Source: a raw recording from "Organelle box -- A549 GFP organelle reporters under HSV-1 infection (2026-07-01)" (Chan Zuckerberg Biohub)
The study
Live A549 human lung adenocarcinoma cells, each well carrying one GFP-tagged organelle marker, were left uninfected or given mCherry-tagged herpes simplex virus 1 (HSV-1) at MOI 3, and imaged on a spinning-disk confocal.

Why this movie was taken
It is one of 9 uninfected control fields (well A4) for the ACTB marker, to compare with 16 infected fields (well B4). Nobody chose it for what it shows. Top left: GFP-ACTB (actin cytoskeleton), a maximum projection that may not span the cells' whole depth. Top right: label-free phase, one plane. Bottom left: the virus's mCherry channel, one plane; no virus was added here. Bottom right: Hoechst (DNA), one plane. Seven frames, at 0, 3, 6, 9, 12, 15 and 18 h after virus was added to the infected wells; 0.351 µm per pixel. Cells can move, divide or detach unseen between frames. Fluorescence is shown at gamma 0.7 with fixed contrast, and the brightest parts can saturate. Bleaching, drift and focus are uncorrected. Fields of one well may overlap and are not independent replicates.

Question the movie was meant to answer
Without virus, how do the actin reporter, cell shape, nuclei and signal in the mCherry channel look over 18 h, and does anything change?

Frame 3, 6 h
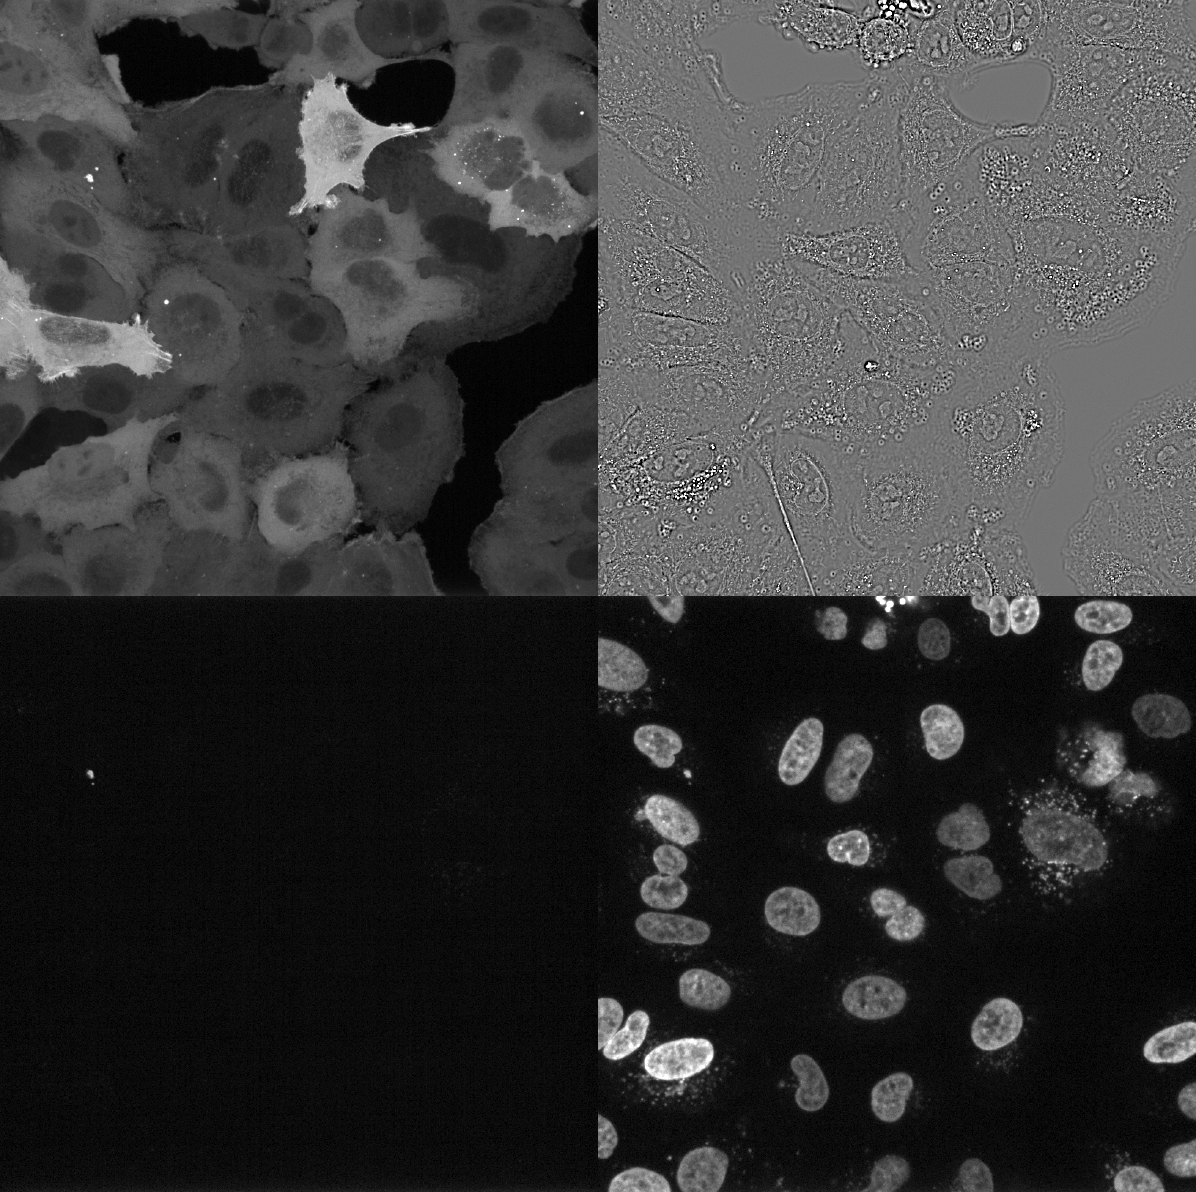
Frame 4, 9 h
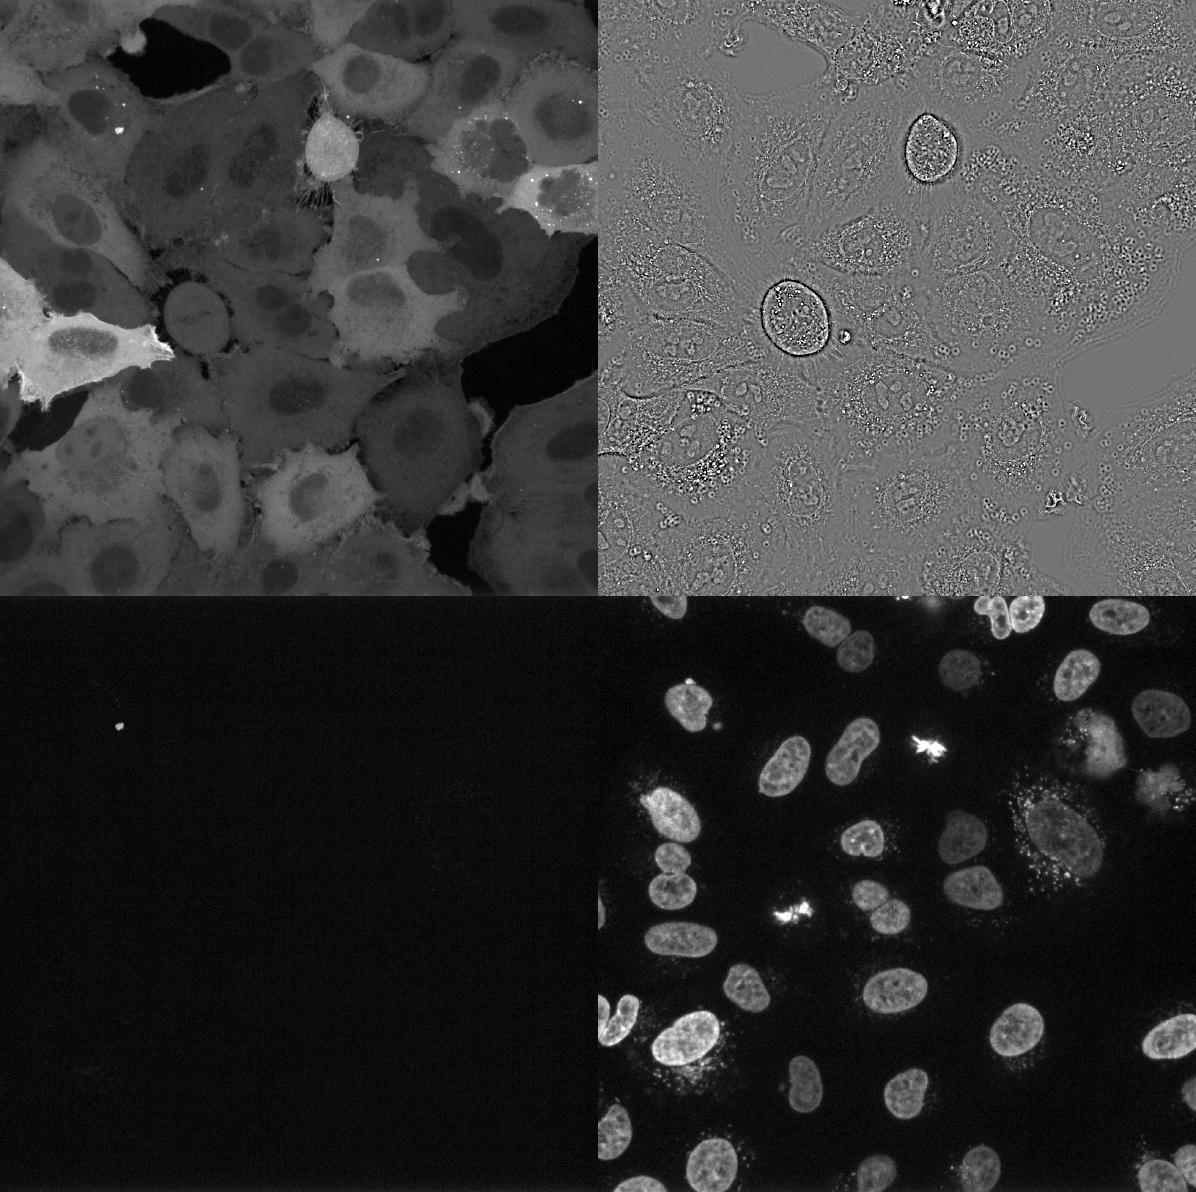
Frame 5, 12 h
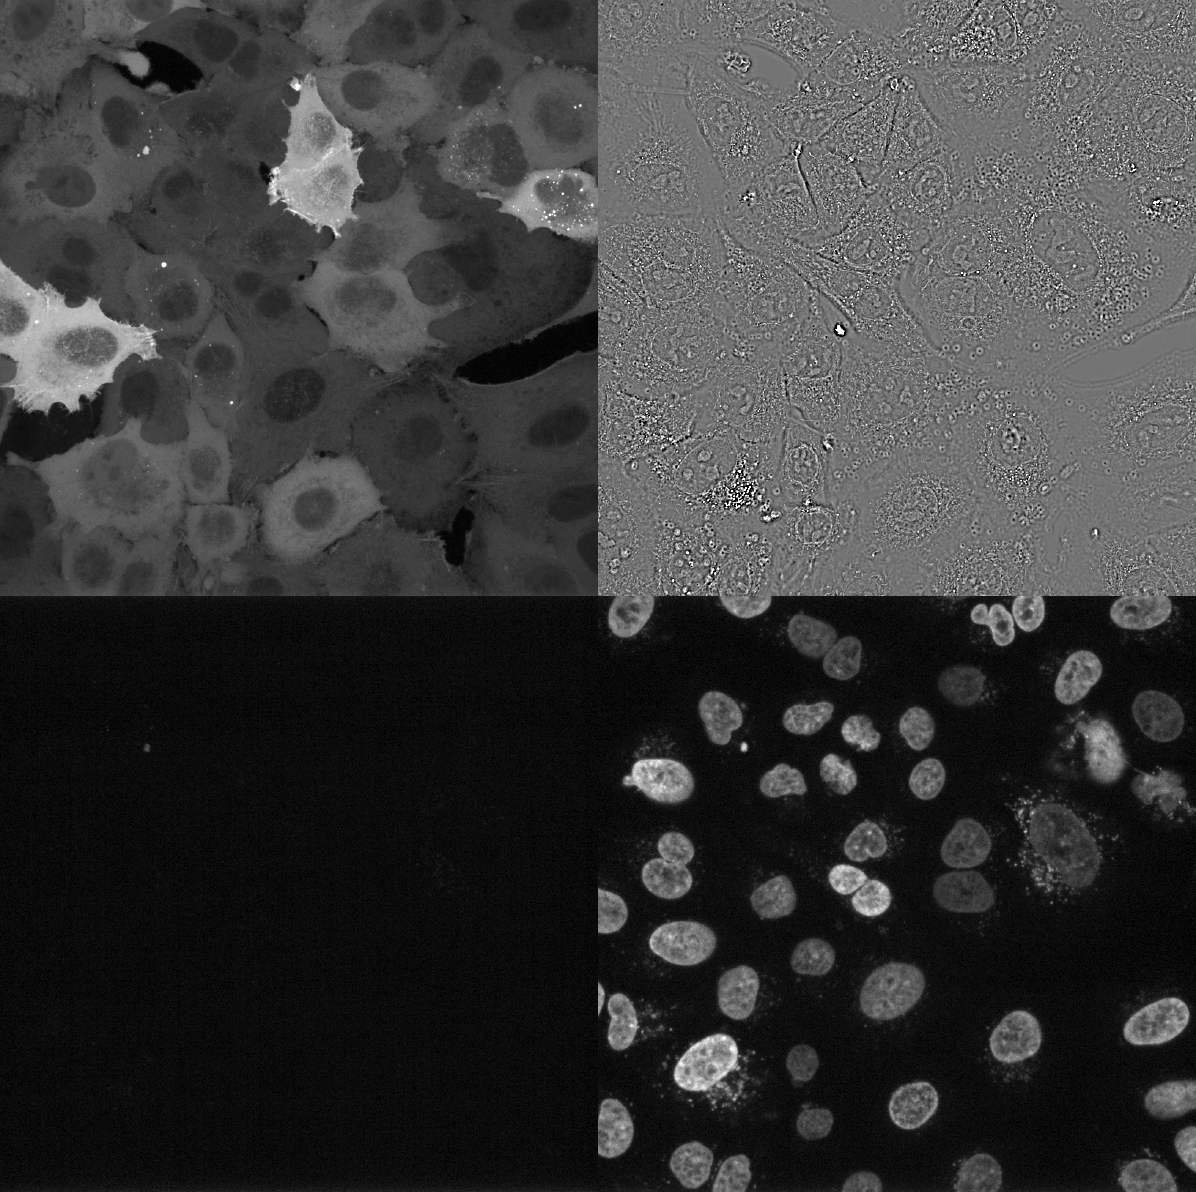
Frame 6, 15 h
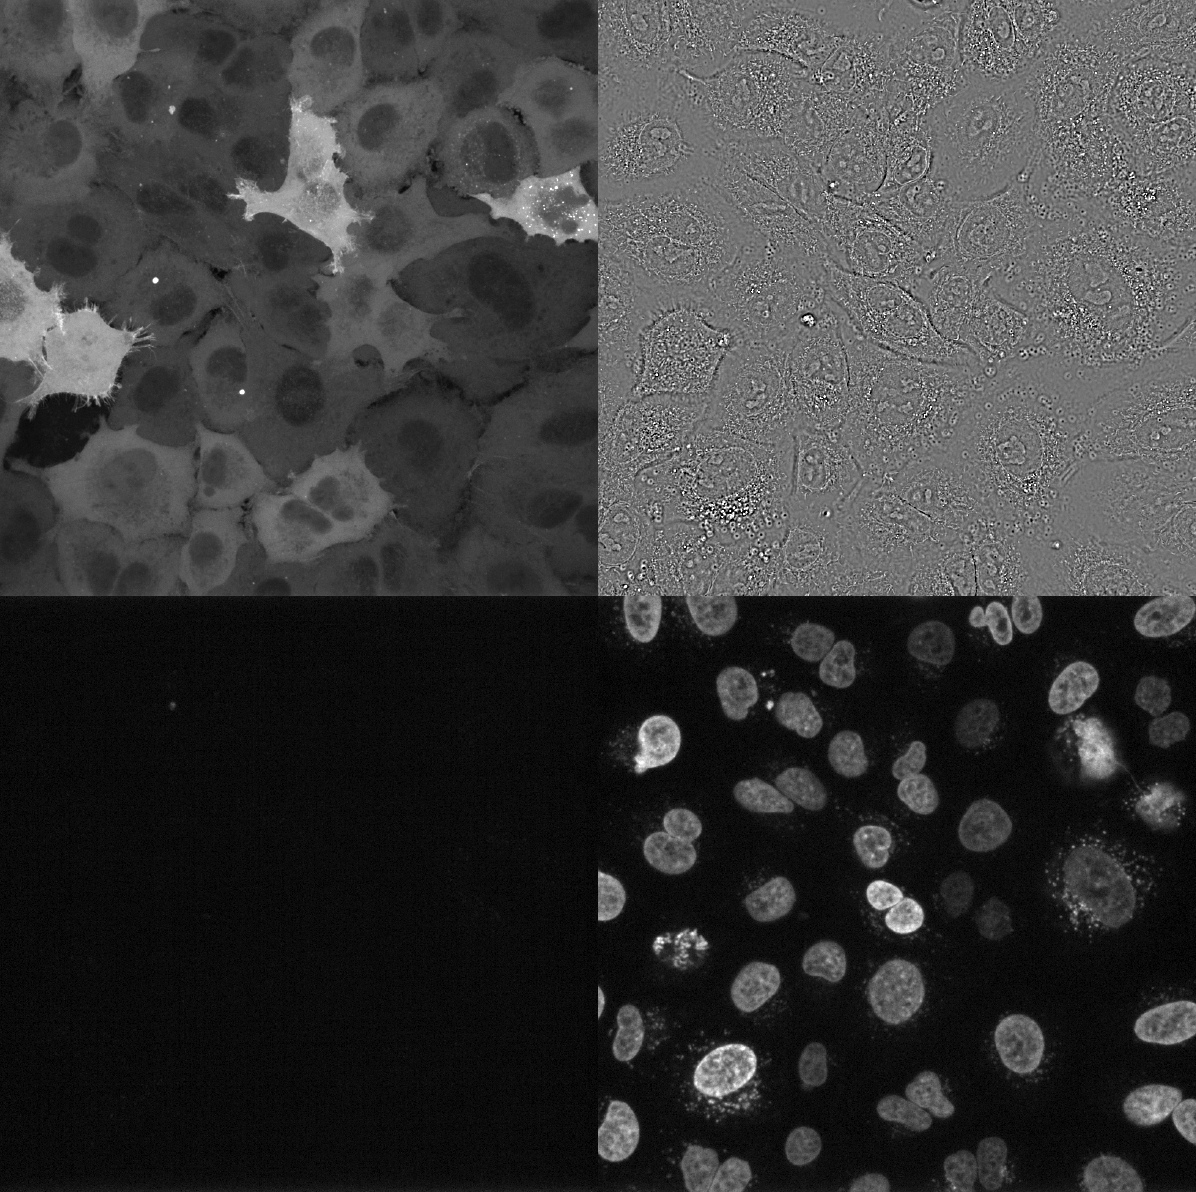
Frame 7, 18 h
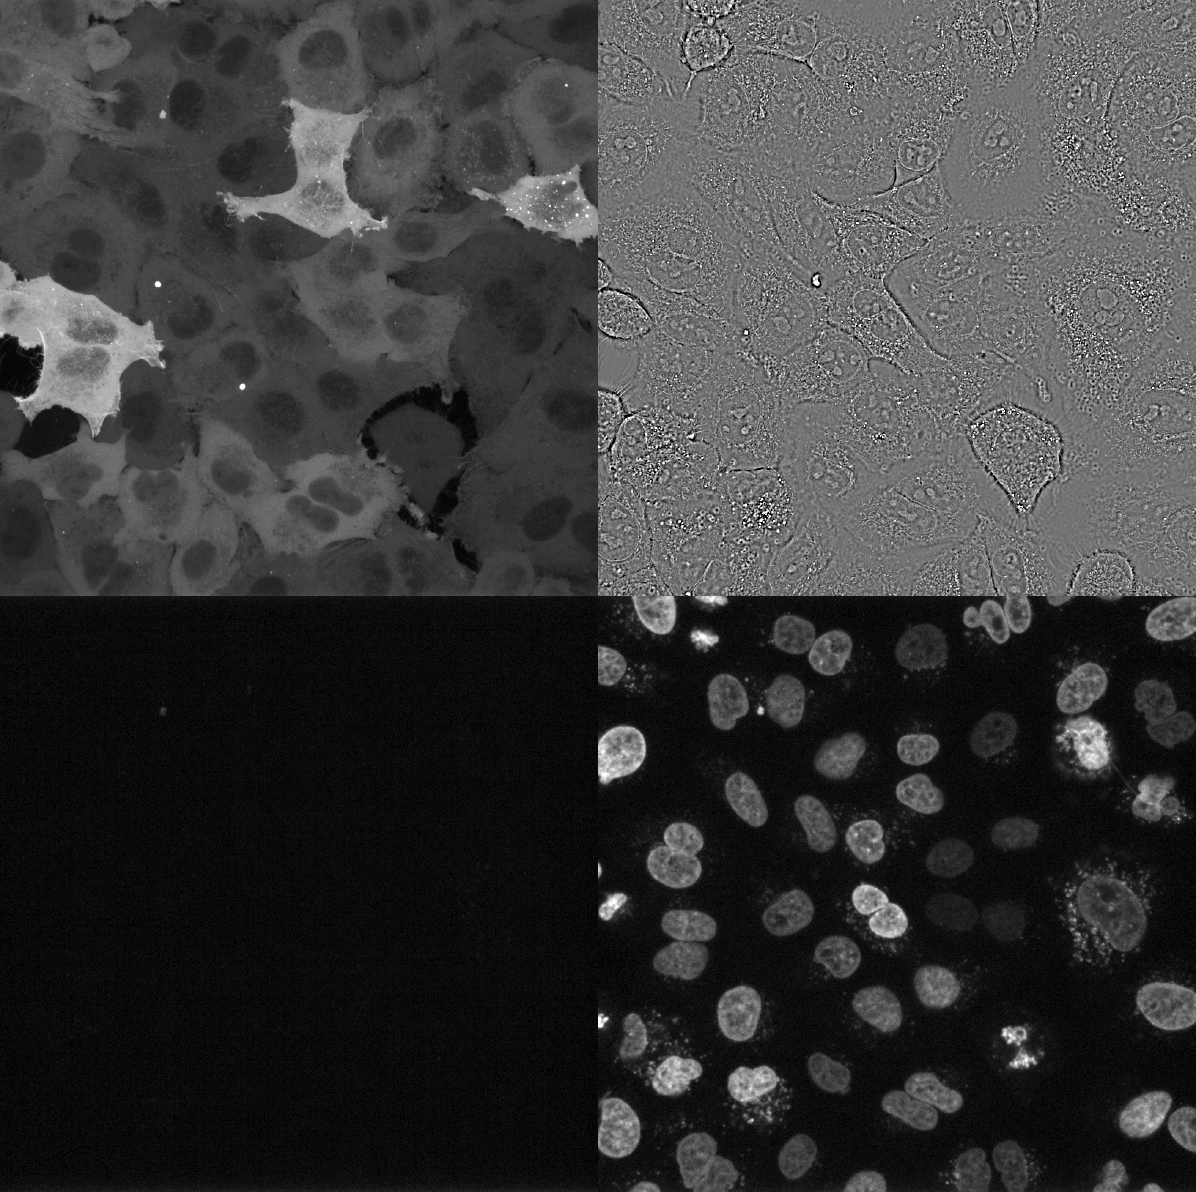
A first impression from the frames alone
Nuclear Hoechst appears to drop stepwise when dim cells divide, with the not-yet-divided neighbour as an internal control. Seen: at 12 h the two adjoining nuclei are similarly dim. By 15 h one has been replaced by two smaller, much dimmer nuclei while its undivided neighbour keeps its signal. By 18 h the neighbour is also replaced by two dim nuclei. Inference: the loss tracks division more than elapsed time. Smaller daughter nuclei with unchanged dye per DNA should not be dimmer per area, so dye may leave chromatin in mitosis and be exported or not rebind. Thin or low daughter nuclei missing the single Hoechst plane are a strong alternative. Other divisions in the field do not leave nuclei this dim.

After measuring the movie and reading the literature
Two faint nuclei gave even fainter daughters
In uninfected lung cancer cells, two faintly stained neighbouring nuclei each gave two daughters about 40% fainter in the single imaged slice, but only 5 of 19 measured divisions dimmed this clearly, and one of these same two nuclei had earlier dimmed just as much without dividing.

First, what is missing: total Hoechst per nucleus cannot be measured, because Hoechst is a single slice, and no histone reference or efflux inhibitor was used. The cause is therefore untested. Single-slice imaging alone could have produced the dimming.

What is seen holds up. Two adjoining, Hoechst-poor A549 nuclei with similar GFP-actin are replaced in turn by pairs of smaller nuclei. The lower goes from 90 units to 45 and 52 between 12 and 15 h while its undivided neighbour keeps 0.94; the neighbour then goes from 120 to 83 and 54 by 18 h. Corrected ratios are 0.57 and 0.64, against 18 of 413 undivided pairs below 0.70. The mitoses fell between frames, so parentage is inferred.

The reading that loss tracks division is only partly supported. The control nucleus itself fell from 189 to 86 and returned to 128 between 6 and 12 h without dividing, and the lower fell from 162 to 90 before it divided. I tested whether the two had simply exchanged places; nuclear texture in Hoechst and phase, and the GFP cell bodies, say they had not. After division the lower cell's daughters lost about another 35-40% in interphase, as their outlines grew. This meets one of the first reader's own refuting conditions, an equal drop without division. The other was not met: the daughters' in-plane signal is less than half the mother's each, though one slice cannot decide this.

Clear dimming is the minority: 5 of 19 divisions in four of nine control fields, including the focal two. Twelve of 19 daughter sums lie between 0.79 and 1.14, and three other dim mothers gave ratios of 0.93-0.96. Single-interval divisions do not differ from undivided nuclei (n = 11, p = 0.12); two-interval ones do (n = 8, p = 0.02), and one pair at 0.30 has a daughter that stays dim for 9 h.

My preferred cause is shifting height or thickness in the slice plus post-mitotic expansion, since intensities also rise. But edge width did not track intensity in 248 undivided pairs or in the 19 divisions, so this remains inference at about even odds. Gradual efflux and mitosis-linked loss remain open. Uneven Hoechst retention and an A549 side population are known; a step at division was not found in print and is not established here.

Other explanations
1. True dye loss around mitosis or early G1 (about 20%). For: in-plane sums 0.57 and 0.62; 5 of 19 divisions below 0.70 vs 18 of 413 undivided pairs; the field_A_4_3 pair at 0.30, with one daughter staying at 71-95 for 9 h. Divisions over two intervals are lower than two-interval undivided tracks (median 0.82, n = 8, vs 1.03, n = 234; p = 0.02), with 3 of 8 vs 20 of 234 below 0.70 (p = 0.03). Against: divisions over one interval do not differ (median 0.93, n = 11, p = 0.12; 0.96, n = 9, p = 0.54 without the focal pair); three other dim mothers (98, 126, 142) gave ratios of 0.96, 0.93, 0.96. When in mitosis dye would go was not measured.
2. Gradual efflux in a Hoechst-poor lineage, not tied to division (about 25%). For: both cells are dim among neighbours from 0 h; the lower cell's daughters keep falling without dividing. Against: interphase rises (86 -> 128). No transporter test.
3. General loss at each division: not supported; 12 of 19 daughter sums are 0.79-1.14 (median 0.89 of all, uncorrected for field decline).
4. Bleaching or field decline: 3-18% median per interval and the neighbour kept 0.94; too small.
5. The two cells exchanging position: tested, not supported.
The remaining ~5% is wrong lineage or segmentation.

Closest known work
Nearest, opened by keyword passages: PMC6123973, live Hoechst 33342 DNA content. It says live cells efflux the dye to varying degrees by cell type, that such fluctuations are characteristic, and it sums daughter signals to recover the mother's ploidy. Same: Hoechst through division in live cells. Differs: end-point measurement after saturation, H322 cells, no stepwise loss. Left as new: only that daughters in 5 of 19 divisions here fall short in one slice, cause unknown.
PMC2234429 (opened): A549 has a Hoechst-low side population with ABCG2 up about 2.5-fold; flow sorting, no time-lapse.
PMC6000669 (abstract only): A549 side population 5.93%, 0.32% with verapamil.
PMC11468280 (opened by keyword passages): days-long Hoechst imaging; low doses did not last 5 days.
PMC3599614 and PMC10906819 (opened by keyword passages): long Hoechst imaging; nothing on division-linked loss in what was returned.
Searches (titles and abstracts only) found no stepwise fall at division.

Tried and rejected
- Fixed-threshold segmentation clipped faint daughters; replaced by half-maximum outlines. Checks were failed scripts.
- My earlier draft called the case an artefact of focus. The edge-width test did not support that, so the label was withdrawn. Edge width is unreliable for very bright or touching nuclei; values outside 2-6 px were left out of the undivided test.
- My draft also treated twofold interphase swings as ordinary; they are rare (3 of 413 below 0.58).
- Position exchange of the two nuclei: rejected, with only 2 of 4 controls clear.
- Mother dimness does not predict fractional loss (Spearman -0.18, p = 0.46, n = 19).
- All 19 pooled against undivided pairs gave p = 0.007, and p = 0.04 without the focal pair, but this mixes one- and two-interval divisions; split by interval, only the two-interval group differs. P values are uncorrected, and the 11 single-interval divisions include the focal pair.
- Divisions were hand-picked from image sheets, so the list is incomplete; 1 of 20 was dropped for merged daughters. Ratios of 1.72 and 1.42 probably include just-formed, still compact daughters.
- Mitotic chromosome totals were not used: they can saturate and stand taller than the slice.

